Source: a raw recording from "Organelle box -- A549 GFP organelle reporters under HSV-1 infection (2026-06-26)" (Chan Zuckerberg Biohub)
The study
Live A549 human lung adenocarcinoma cells, each well carrying one GFP-tagged organelle marker, are left uninfected or given mCherry-tagged herpes simplex virus 1 at MOI 3 and imaged by spinning-disk confocal.

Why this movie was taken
It is one of 32 infected fields (wells B4, C4) filmed with this marker, alongside 9 uninfected control fields (well A4), to record organelles and infection together. Nobody chose it for what it shows, and it may be uneventful. Four panels show one field: top left, GFP-tagged ACTB (actin cytoskeleton), maximum projection that may not span the whole cell depth; top right, label-free phase, one plane; bottom left, the virus's mCherry, which fills infected cells, one plane; bottom right, Hoechst (DNA), one plane. Seven frames, at 0, 3, 6, 9, 12, 15 and 18 h after virus was added; 0.352 µm per pixel. Cells can move, divide or detach unseen between frames. Fluorescence is shown at gamma 0.7 with fixed contrast, and the brightest parts can saturate. Bleaching, drift and focus are not corrected. Fields of one well may overlap and are not independent replicates.

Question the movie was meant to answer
What, if anything, changes in the actin reporter, cell shape, nuclei and viral signal over 18 h after virus is added, and when?

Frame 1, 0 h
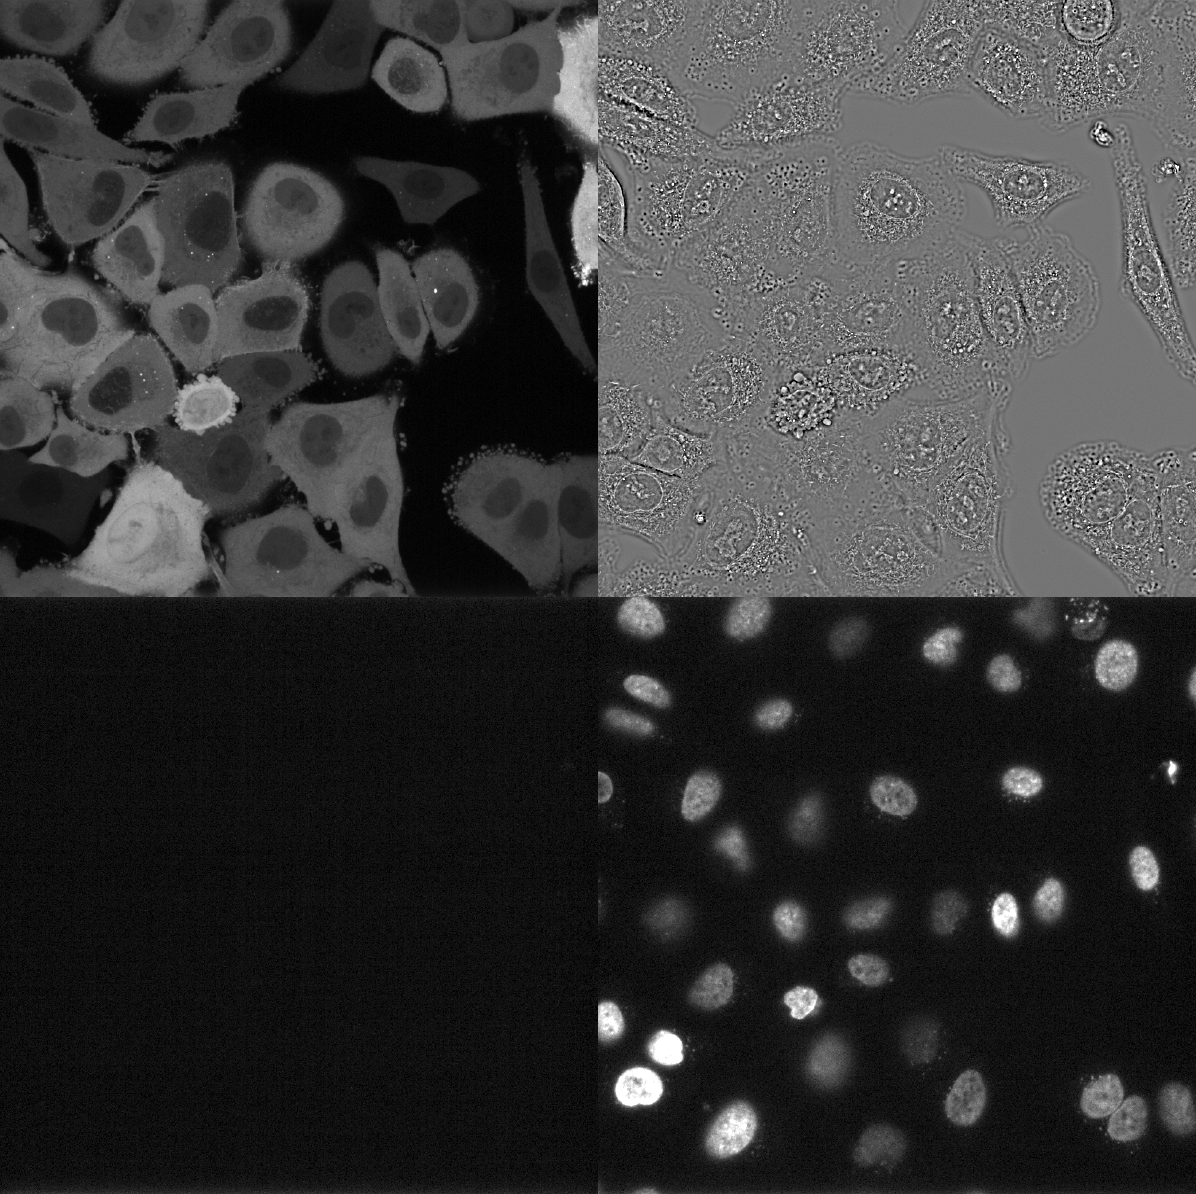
These A549 cells are a lung epithelial line growing as a loose, subconfluent sheet, and the experiment asks how their actin cytoskeleton, shape and nuclei hold up as HSV-1 takes over. Actin cycles between soluble monomers and filaments that support the cortex, protrusions and adhesion. GFP-ACTB reports both pools, so a smooth glow can hide filaments. In other work, HSV-1 delivers its genome to the nucleus, expresses its genes in a timed cascade and builds replication compartments that push host chromatin aside, while infected cells often round up.

At this point the cells show no sign of viral gene expression: mCherry is at background everywhere, as expected before the virus has had time to make protein. That does not tell us which cells have taken up virus. Most cells are spread and polygonal, with GFP-actin diffuse in the cytoplasm, about half as strong over the nucleus, and few distinct fibres. Its level differs widely between neighbours, probably through unequal reporter expression. Small beads stud many free edges, possibly blebs or retracting protrusion tips. Most nuclei are smooth, filled ovals. A compact, knobbly, actin-bright cell with a dense, lobed nucleus is probably blebbing under stress. A round cell at the upper edge carries bright Hoechst specks, but these lie largely beside a dim, intact nucleus, so they do not mark it as dying.

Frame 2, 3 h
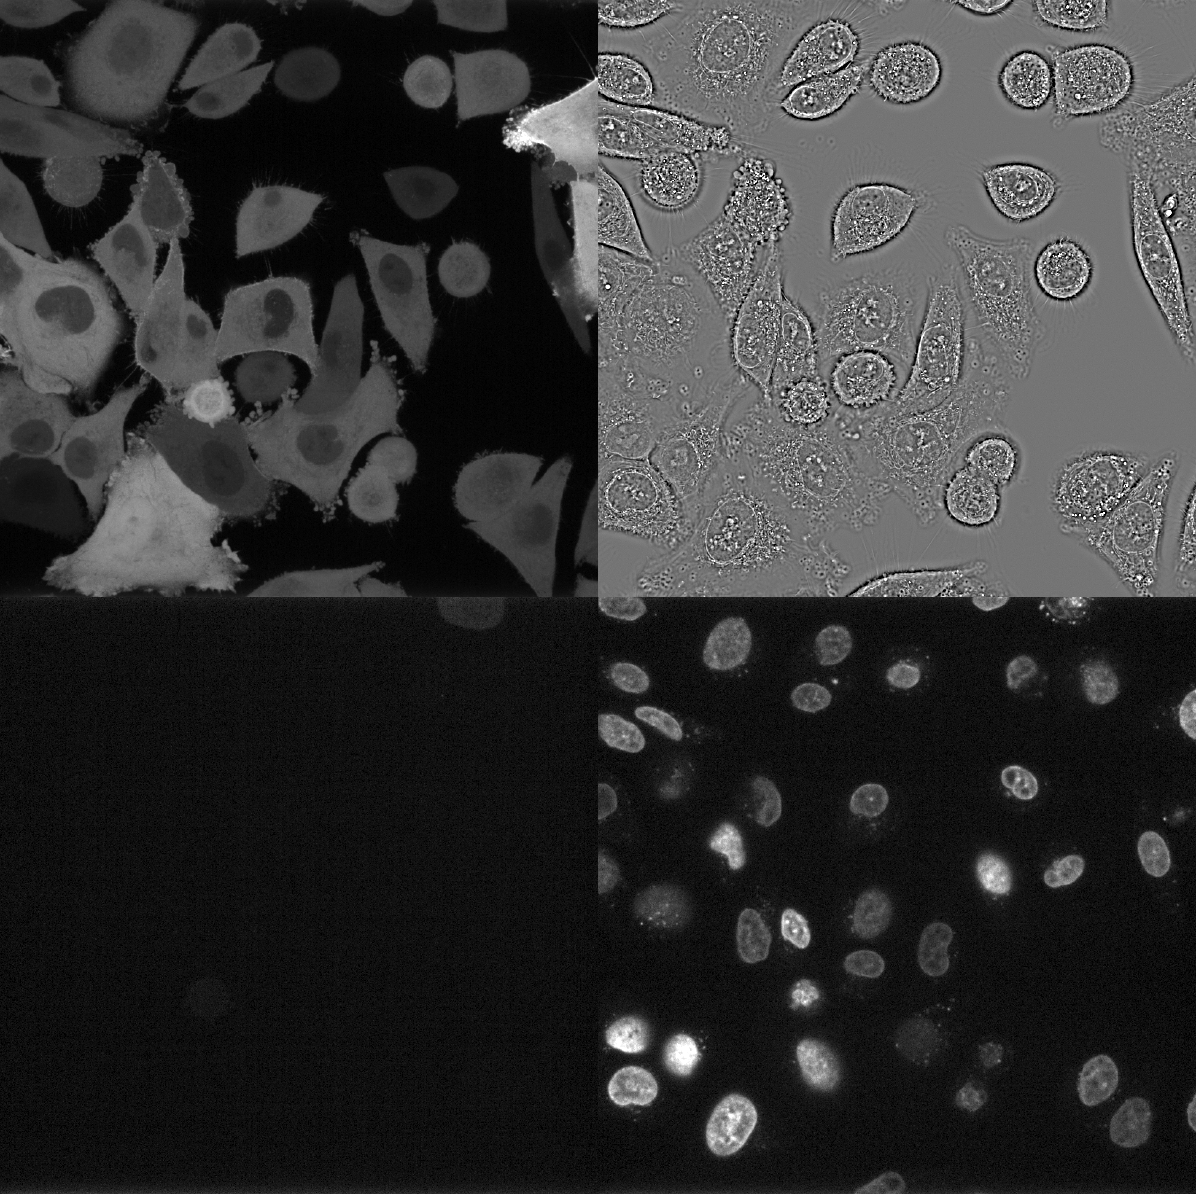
The cells are pulling in their edges and losing contact with their neighbours, the first clear change in shape. Cell cover falls from about 74% to 58% of the field, and several cells are now round and phase-bright, some with fine radiating threads, probably retraction fibres left where adhesions held. Uninfected fields filmed on the same schedule stay flat, so this follows the inoculum, and early HSV-1 proteins weakening adhesion or raising contractility is the likeliest cause. Mitosis explains part of it: a cell with one large nucleus at 0 h is now a rounded pair in contact, each with a small nucleus, probably a late division.

GFP-actin remains mostly diffuse, with knobs on many margins, but nuclei stand out less from the cytoplasm, partly because cytoplasm stacks over the nucleus as cells round.

Viral gene expression is only just detectable: mCherry is faint in one cell at the upper edge and in the compact, actin-bright cell. Larger, equally GFP-bright cells lack it, arguing against spillover, and the compact cell had none at 0 h, arguing against autofluorescence. Most rounded cells are still mCherry-negative, so rounding precedes detectable reporter here.

Many nuclei now have crisper rims, and about one in seven has a dark interior, suggesting chromatin is moving outward as replication compartments begin to form; sharper focus and nucleoli could contribute.

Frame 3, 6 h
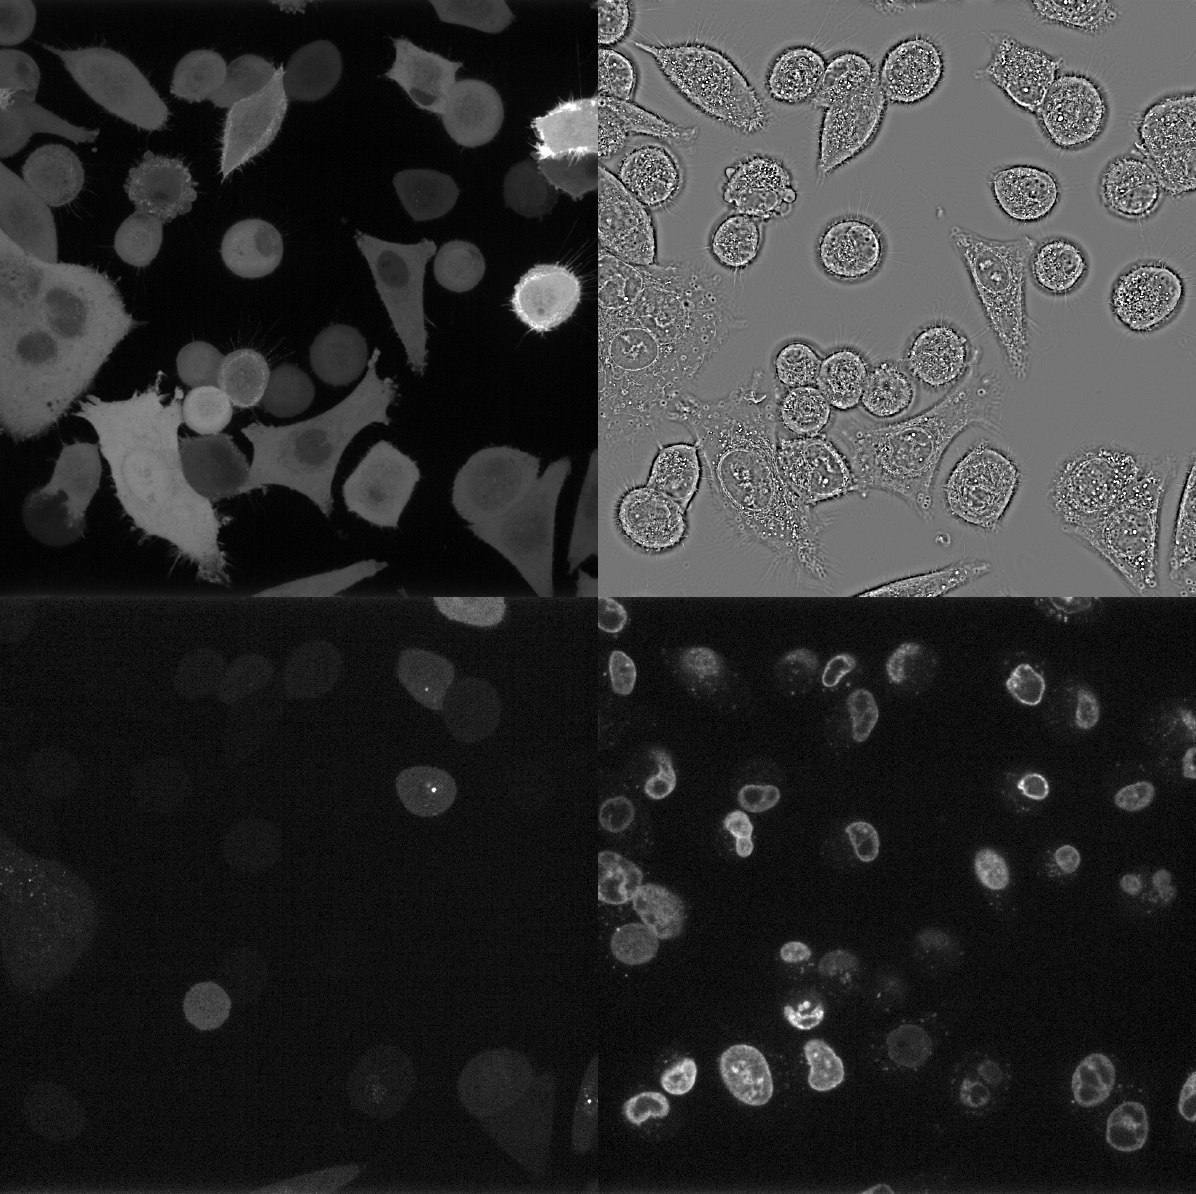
Infection has now become visible across much of the population, while cells keep retracting until they cover under half the field. Weak mCherry fills many cells, with stronger signal in a few. One of the strongest has dim GFP-actin, so this is viral expression and not spillover. The unequal onset probably reflects different viral doses and progress through the gene cascade; in Vero cells given an mCherry HSV-1 at MOI 5, onset likewise varied by more than 3 h [PMC5671993].

The cluster around the compact cell, whose knobs have gone, has collapsed into spheres. Some round cells show a brighter cortex and long retraction fibres, consistent with contraction as adhesions fail. Uninfected cells at this time are still spread. Rounding and mCherry still do not match: a large multinucleate cell is positive yet flat, while some round cells remain dark. GFP-actin is now nearly as strong over many nuclei as in the cytoplasm, a contrast uninfected cells keep; rounding explains only part of this if actin is also entering nuclei.

The rounded pair has become one weakly positive cell with two nuclei, suggesting its division failed to complete or the daughters fused.

Roughly two in five nuclei have DNA rims or crescents around dark interiors, strengthening the case for replication compartments. Two positive cells carry a bright mCherry spot over or beside such a nucleus, and the multinucleate, binucleate and an edge cell have clusters of smaller spots, perhaps viral protein.

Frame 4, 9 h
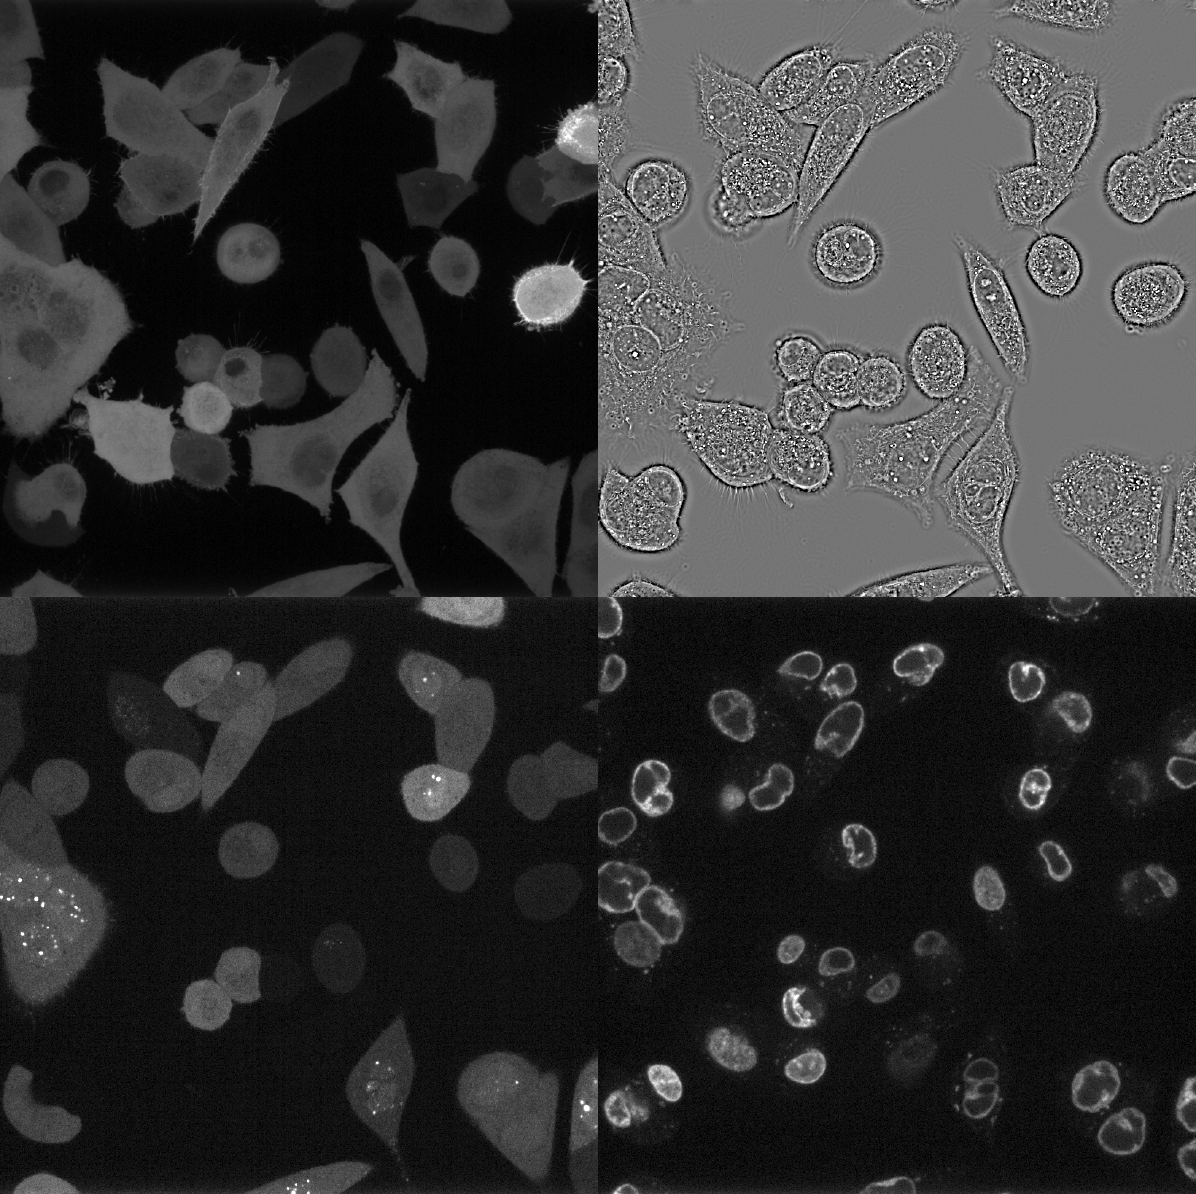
Viral protein output rises steeply over this interval, while several rounded cells re-establish adhesion. mCherry now fills most cells, yet at least eight stay dark, among them the flat cell and two angular cells beside the round cluster, a small round cell within it, and a spindle cell. One angular cell is strongly GFP-bright, again ruling out spillover; it has contracted and left retraction fibres without detectable viral reporter.

Several round cells in the upper groups have spread or elongated as their mCherry rose, so rounding is partly reversible. Other cells stay round, and total cell cover has not recovered. Uninfected cells never went through this rounding, so a transient response to infection or to the inoculum explains it better than imaging stress. GFP-actin stays mostly diffuse, with spikes along the new edges and no obvious stress fibres, and it remains weakly excluded from many nuclei.

More than half the nuclei show thin DNA rims around dark interiors, as expected if replication compartments are enlarging and displacing host chromatin [PMC6832731]; the dark contracted cell's nucleus remains mottled. mCherry puncta have grown and multiplied over and around nuclei, most strikingly in the multinucleate cell, perhaps marking viral protein or assembly clusters. At the lower left, a positive cell bends around a dark neighbour, but GFP shows the two overlapping in height, so stacking is enough to explain the arc.

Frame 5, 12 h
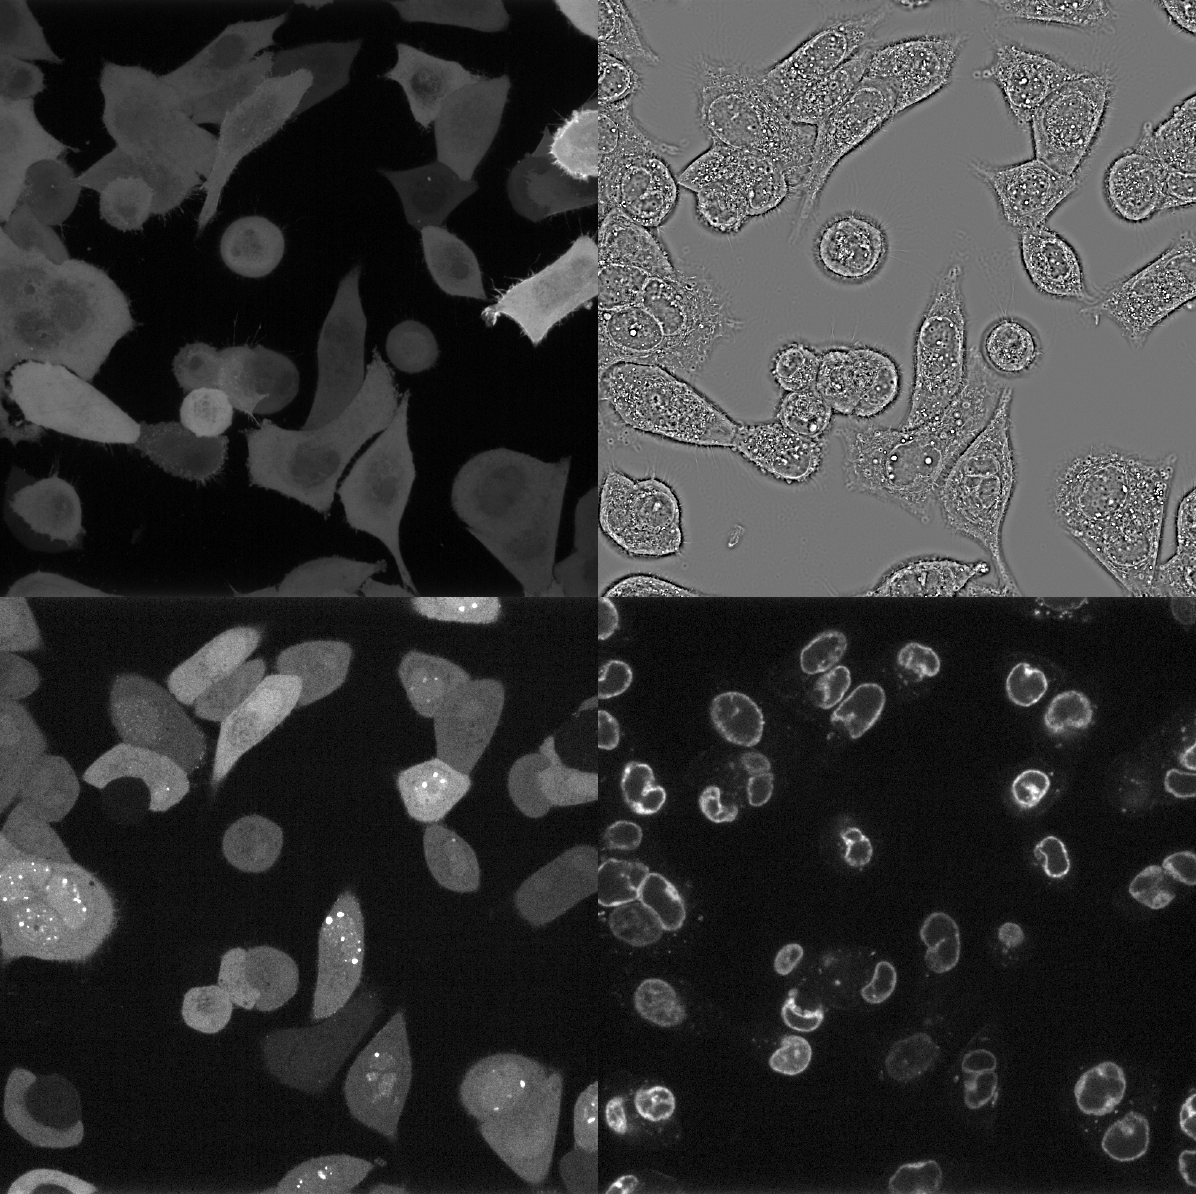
Infection keeps advancing unevenly, and several infected cells are regaining adhesion. The round cell beside the cluster, barely positive at 9 h, has become a long, attached cell with strong mCherry puncta and a nucleus rimmed by DNA. The oval and very GFP-bright cells near the right-hand edge have also spread as mCherry rose. High viral output therefore does not yet force rounding. By contrast, the mCherry-negative spindle cell has probably become the round, dark cell nearby, with its nucleus now partly outside the imaged plane.

The flat cell below the cluster is now weakly positive, but the GFP-bright contracted cell has elongated and remains dark, with a mottled nucleus. Its neighbour is also negative, consistent with delayed or absent infection.

In the multinucleate cell and some others, mCherry is now visibly enriched in nuclei, suggesting viral protein is accumulating there, often alongside puncta. Infected cells at the upper left, lower left and right edge curve around much dimmer cells. These enclosed cells are no longer negative: each has faint mCherry, and the lower-left one already has a DNA rim with a partly dark interior, so they are in early infection. GFP shows the pairs overlapping in height, so close stacking explains the crescents without engulfment. GFP-actin stays largely diffuse, without stress fibres, and is only slightly dimmer.

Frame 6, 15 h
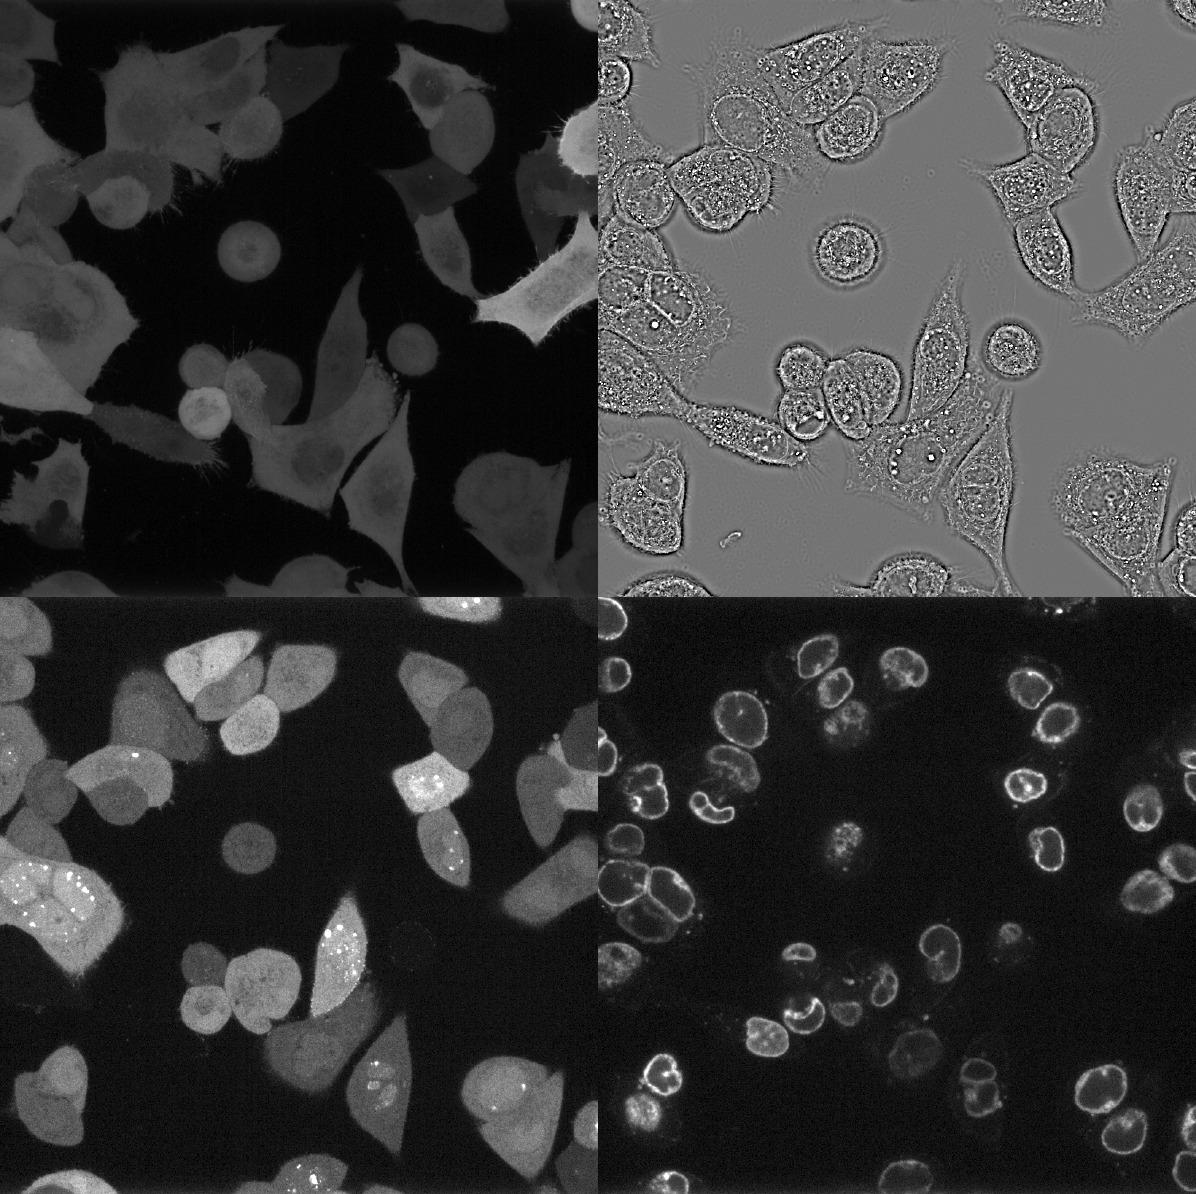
Infection is reaching many of the holdouts. Cells partly enclosed by infected neighbours and the small dark cell in the round cluster now carry clear mCherry, through slow onset or virus from nearby cells. The lower-left enclosed cell already outshines its partner and has a clear DNA rim, while the upper one is still dimmer than its partner. GFP and mCherry both keep a sharp boundary within each pair, so they have not evidently fused. The GFP-bright contracted cell is barely above background and its now elongated neighbour remains negative; both have mottled, filled nuclei.

Shape still does not track viral output. The brightly positive spindle cell in the upper group has rounded. Its DNA rim and that of the isolated round cell now look like irregular clumps, which may only mean that these tall cells' nuclei are being cut near their top or bottom; damage cannot be told from focus here. Meanwhile, infected cells at the right edge and the lower left have spread. GFP-actin remains diffuse but has dimmed across the field, by more than in uninfected cells.

The round, formerly negative cell is just detectable, with fine mCherry dots ringing its outline, perhaps virus particles on its surface or early viral protein. Its small, faint nucleus lies mostly out of plane. The elongated cell above the flat one gains many fine mCherry puncta, some along its margin, possibly viral assemblies.

